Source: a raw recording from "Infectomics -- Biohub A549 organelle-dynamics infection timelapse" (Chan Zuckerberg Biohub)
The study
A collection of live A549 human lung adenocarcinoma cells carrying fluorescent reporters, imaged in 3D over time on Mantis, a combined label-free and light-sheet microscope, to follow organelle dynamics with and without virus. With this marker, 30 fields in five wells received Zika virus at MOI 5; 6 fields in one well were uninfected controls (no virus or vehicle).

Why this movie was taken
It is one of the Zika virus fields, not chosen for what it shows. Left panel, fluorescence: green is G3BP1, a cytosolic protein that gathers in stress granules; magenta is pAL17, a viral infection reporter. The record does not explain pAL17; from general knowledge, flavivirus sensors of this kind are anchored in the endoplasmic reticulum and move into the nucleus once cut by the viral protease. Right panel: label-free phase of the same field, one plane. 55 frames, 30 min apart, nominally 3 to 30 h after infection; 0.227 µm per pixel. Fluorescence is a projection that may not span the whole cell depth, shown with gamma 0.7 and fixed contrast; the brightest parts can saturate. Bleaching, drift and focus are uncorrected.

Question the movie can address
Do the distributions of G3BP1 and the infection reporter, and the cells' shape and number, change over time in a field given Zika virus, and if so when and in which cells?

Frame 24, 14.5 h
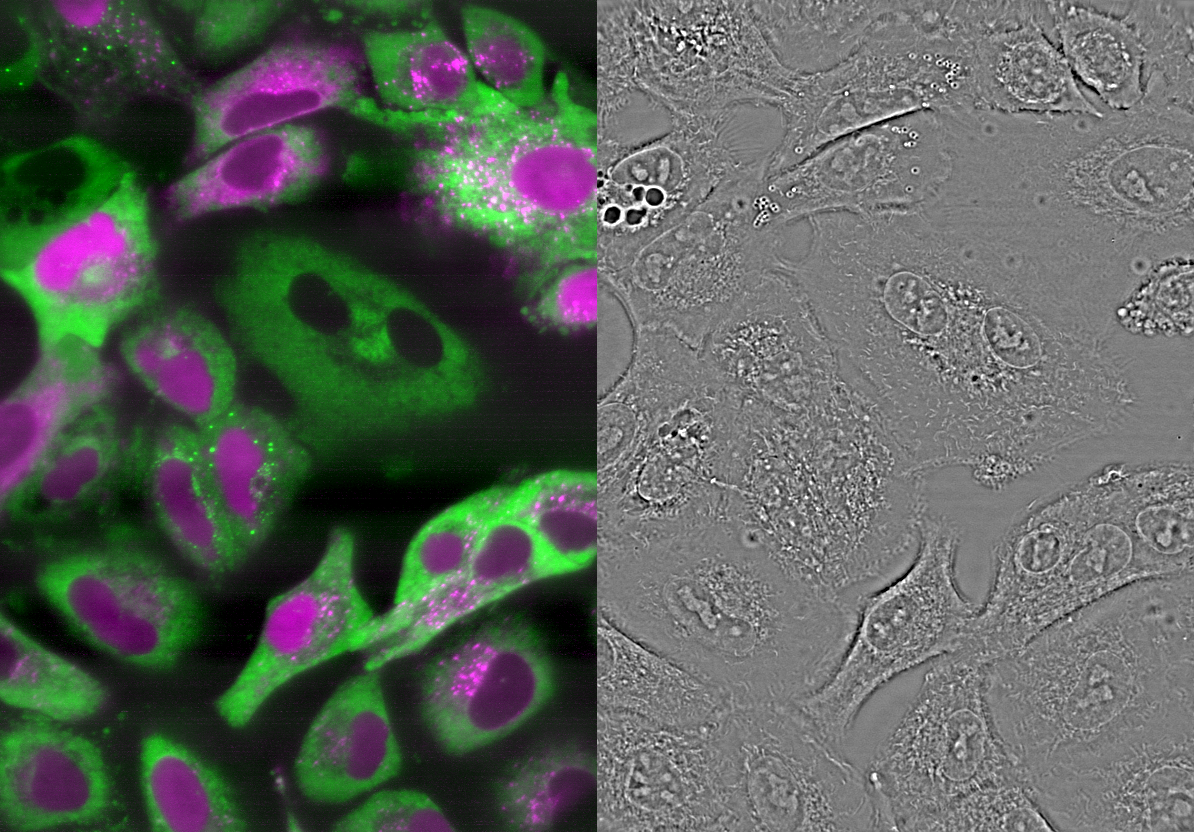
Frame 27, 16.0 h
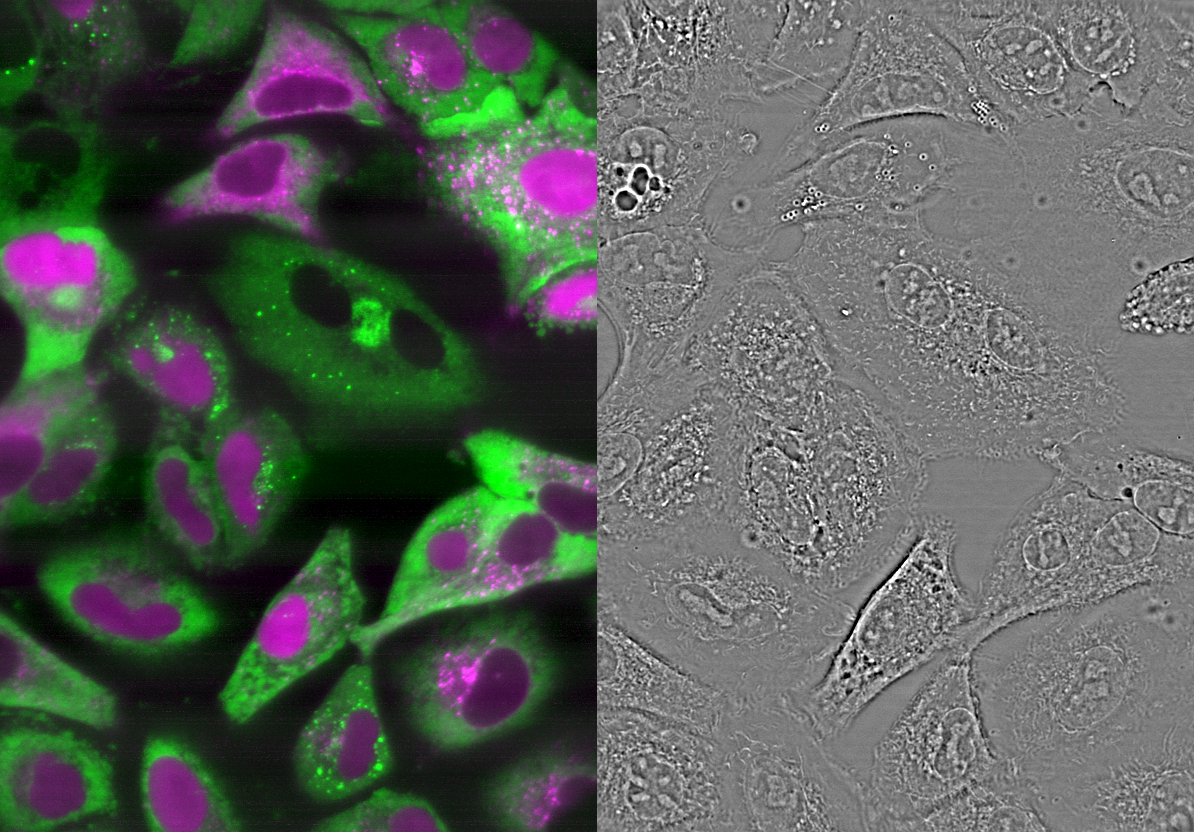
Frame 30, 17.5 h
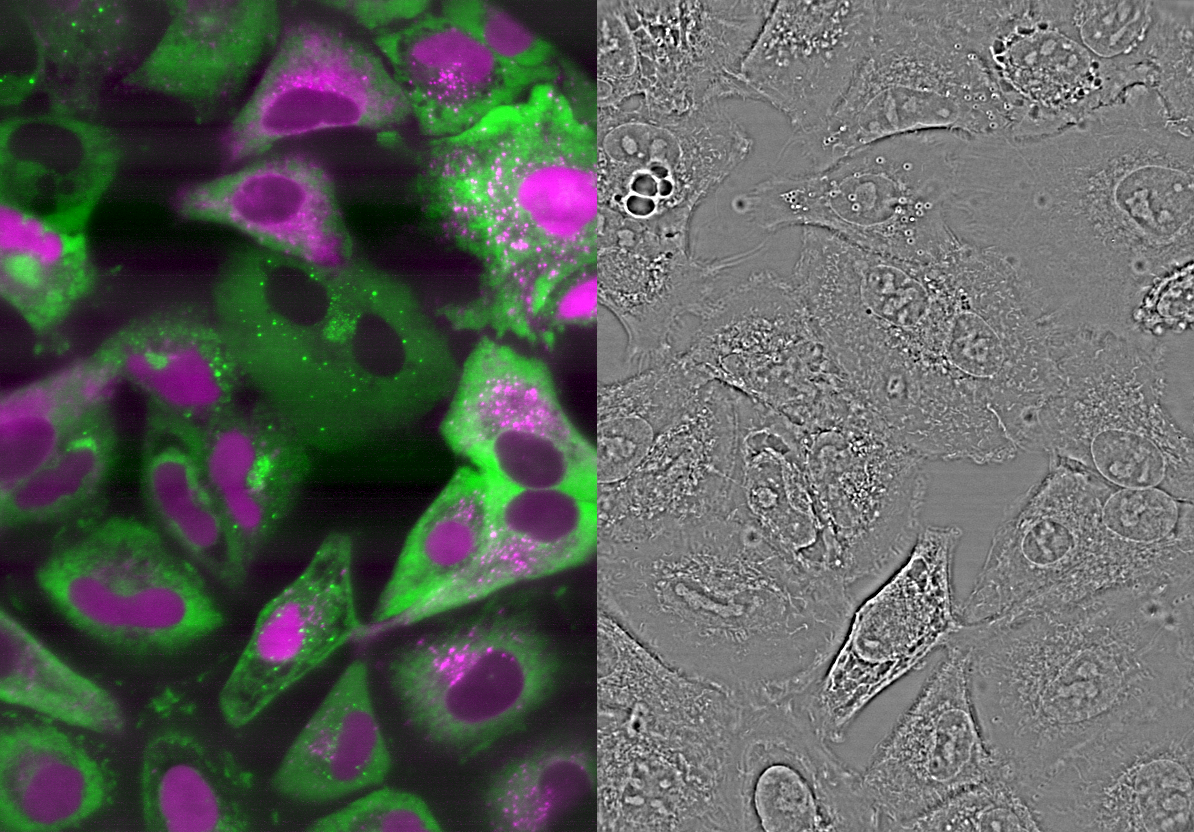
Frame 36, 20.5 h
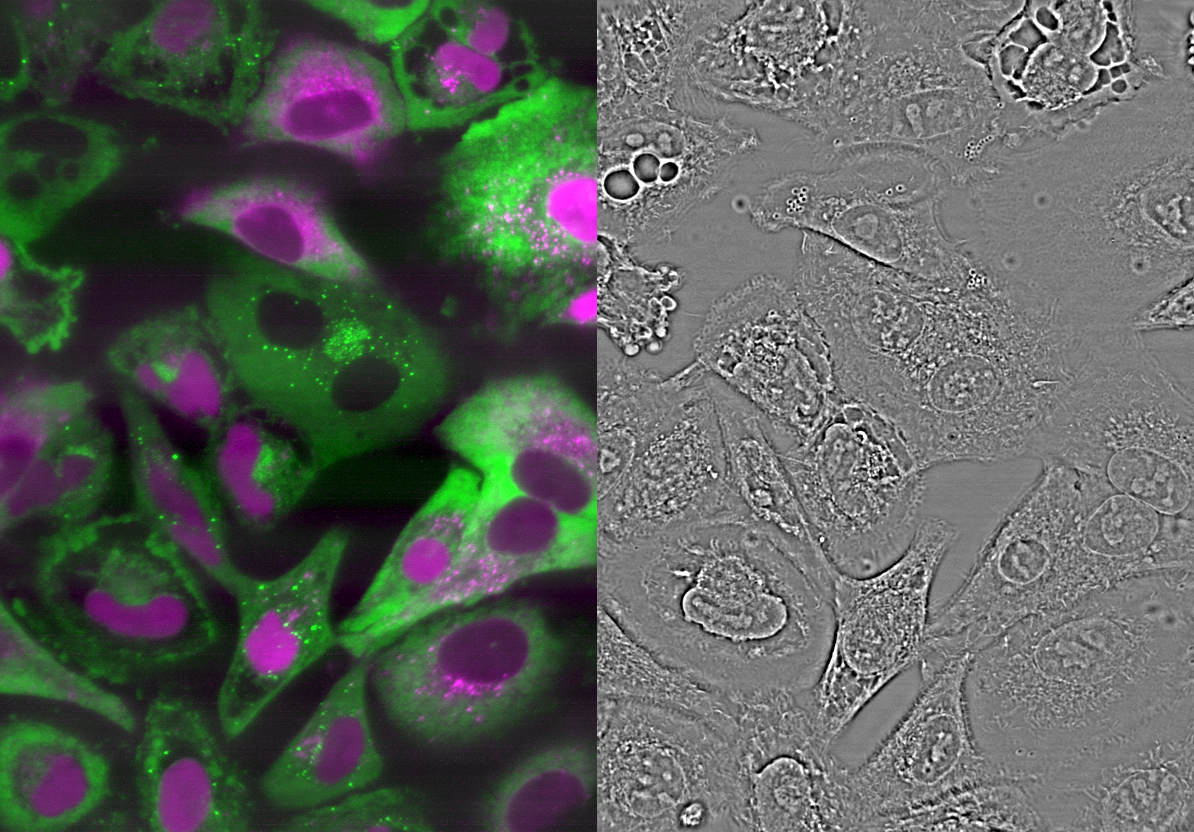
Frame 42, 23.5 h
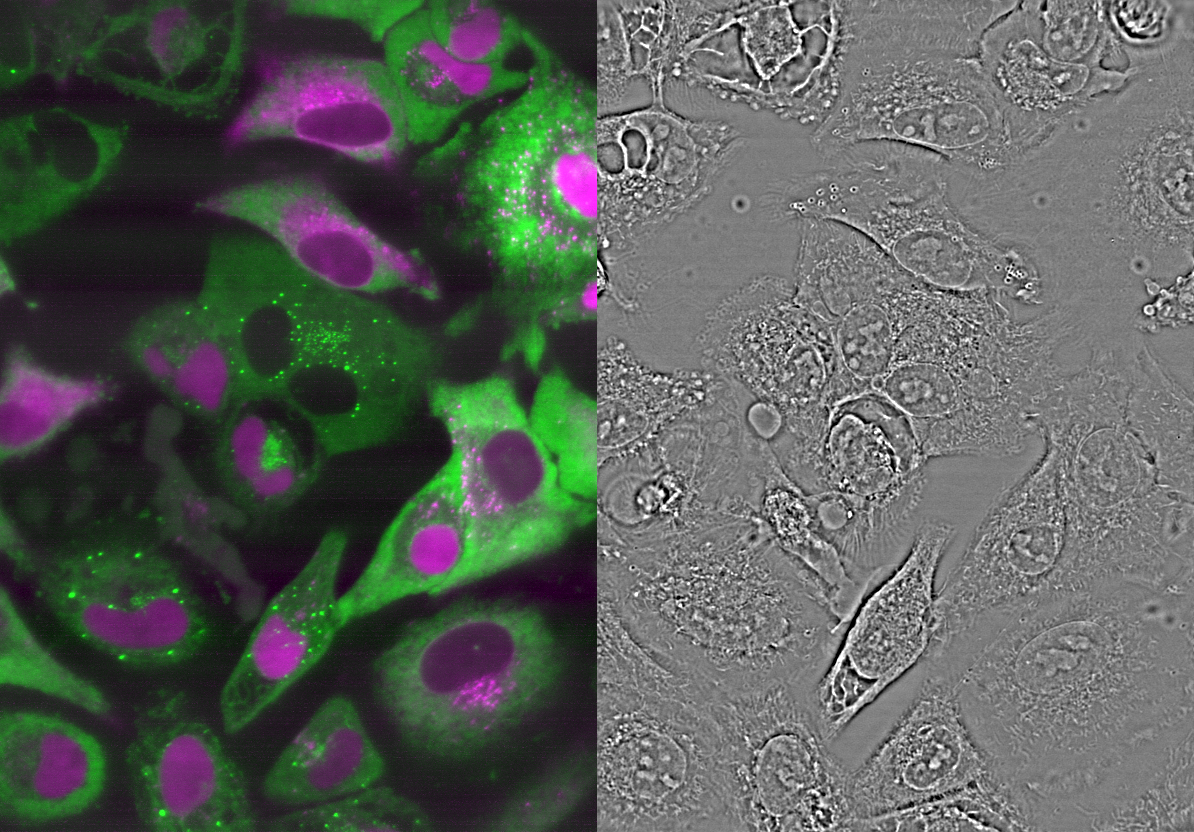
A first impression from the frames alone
A G3BP1 patch forms before the granules, collapses, rebuilds as dots and behaves as a separate pool. Frames: G3BP1 gathers in a mesh between the nuclei at 14.0-14.5 h and becomes dense by 16.0-16.5 h. It drops to a faint cluster by 17.5 h, rebuilds as a crowd of fine dots by 19-20.5 h, then disperses. The scattered foci appear only at 15.5 h and persist throughout. Knowledge: G3BP1 can bind Zika RNA, and replication sites cluster beside the nucleus. Inference: G3BP1 may be recruited to a replication or MTOC-associated compartment and then released, perhaps as viral factors or RNA load change. A simple growing stress granule does not fit the mesh texture or the loss while the granules stay.

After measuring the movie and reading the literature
G3BP1 patch beside nucleus dims, then rebuilds
In a field of cells given Zika virus, three of three measured cells built a patch of the stress-granule protein G3BP1 beside the nucleus that dimmed sharply and then brightened again; in the one cell where both were measured, the small granules elsewhere stayed while the patch dimmed.

Tests the claim needs and that could not be run: 3D intensity, stains for viral RNA, NS3, Golgi and centrosome, and FRAP. The data are a projection that may not span the cell, so part of the dimming could be produced by a depth change.

What is seen. In the binucleate cell a G3BP1-poor zone between the nuclei becomes a bright mesh from 13.5 h, two hours before scattered granules at 15.5 h. It peaks at 16.5 h at 3.7 times cytosol, loses about 80% of its excess by 17.0 h, returns to about half the peak by 20-21.5 h and fades. Saturation makes the 80% a lower bound. Granules number 12 before and 13 after the drop.

Two neighbours were also measured. U falls from 138k to 32k to 9k between 22.5 and 23.5 h, with steady local cytosol, and returns to 78k. L dips from 206k to 106k at 21 h and climbs to 292k, but its cytosol signal falls too, so a height change may explain it. Thus 3 of 3 measured cells dim and rebrighten, two of them without that confound; all are from one field and were chosen for visible patches. The steps are asynchronous, which excludes a field-wide focus jump but not shifts within a cell.

Against my reading: at 17.0 h the granules become sharper, the thresholded patch area shrinks (111 to 67 to 40 um2), and cytosol does not rise at once as released protein should make it. Levels of patch and cytosol are uncorrelated. In L, large granules disperse before the patch brightens, and in D5 patch and granules come nearly together. So a separate pool is supported in one cell and not established.

Patches themselves repeat: by eye in 3 of 3 other Zika movies and in 0 of 2 control movies, all controls from one well. The automatic detector did not separate these cleanly.

The location has a likely explanation. Zika builds a compartment beside the nucleus, toroidal around the centrosome (PMC13517270), and one C5 cell shows a ring. G3BP1 is already known, in fixed cells, to sit with Zika dsRNA and in replication-complex fractions (PMC6613768). The compartment identity here is inferred; the binucleate cell has no measurable reporter.

What remains new, within a limited search of open papers, is the live time course: occupancy that drops and recovers. Its cause is untested.

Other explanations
1) Depth or focus change moves the patch partly out of the projection: ~25%. For: sharper granules, no immediate cytosol rise and a smaller thresholded area at f29-30. Against: the site between the nuclei is still marked by dim dots at f29, and at that step neighbour L rises 189k to 240k and U is flat, 91.6k to 92.2k; that excludes a field-wide jump but not a shift within this cell. For cell L at f36-37 this rival is strong, because local cytosol falls 132 to 114 to 84.
2) Patch is part of the stress-granule response (granules at the MTOC, or granule oscillation as recalled for other viruses): ~30%. For: late patch is dot-like; in L a wave of large granules disperses before the patch brightens; in D5 patch and granules come nearly together. Against: patch leads granules by ~2 h and dims without them in the binucleate cell.
3) Excluded volume: rejected; the region goes from below cytosol to 3.7x cytosol.
4) Bleaching or illumination: rejected for the drop; field percentiles nearly flat at f28-29 (103 to 106 median, 222 to 222 p75).
5) Normal feature of the reporter line: <10%; two control fields show only small juxtanuclear specks by eye, one control well.

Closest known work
Nearest, opened: PMC6613768. Zika MOI 5, Huh7, fixed at one day: G3BP1 strongly colocalises with dsRNA, is in replication-complex fractions and colocalises with E. Same: G3BP1 at replication sites. Left as new: time course in live cells, sharp dimming and rebrightening, order relative to granules.
PMC13517270 (passages): Zika compartment is a toroid beside the nucleus with the centrosome in its core (cited earlier work); no G3BP passage returned. Same shape and place, no G3BP1.
PMC13288479 (passages): asymmetric replication vesicles at the MTOC in A549, Zika and West Nile; G3BP1 shown for West Nile granules. Fixed.
PMC10830107 (passages): G3BP1-dependent condensation of Zika and other viral RNAs; the replication-organelle passages read concern SARS-CoV-2, where G3BP1 is excluded.
PMC10754076 (abstract; only one opening passage): live imaging of flavivirus compartments by ER, not G3BP1.
PMC12265164 (not opened; abstract): live Zika RNA imaging.
Oscillating stress granules in hepatitis C infection: recalled only; two searches did not return it, so not tested.

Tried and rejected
Automatic nucleus tracking failed. Automatic patch detector gave 15.9-23.6 hits/frame late in infected fields but also 8.0 and 11.4 in controls, so it does not show absence in controls; that rests on eye. Its spot count went 105-237 early to 288-448 late in infected fields, against 213 to 181 and 151 to 204 in controls. Mass balance found no level correlation. L at f19-21 is unreliable (local cytosol 87-91 then 183). Withdrawn from my first version: that the outline stays unchanged, that patches precede granules generally, and that independence from granules holds beyond one cell.

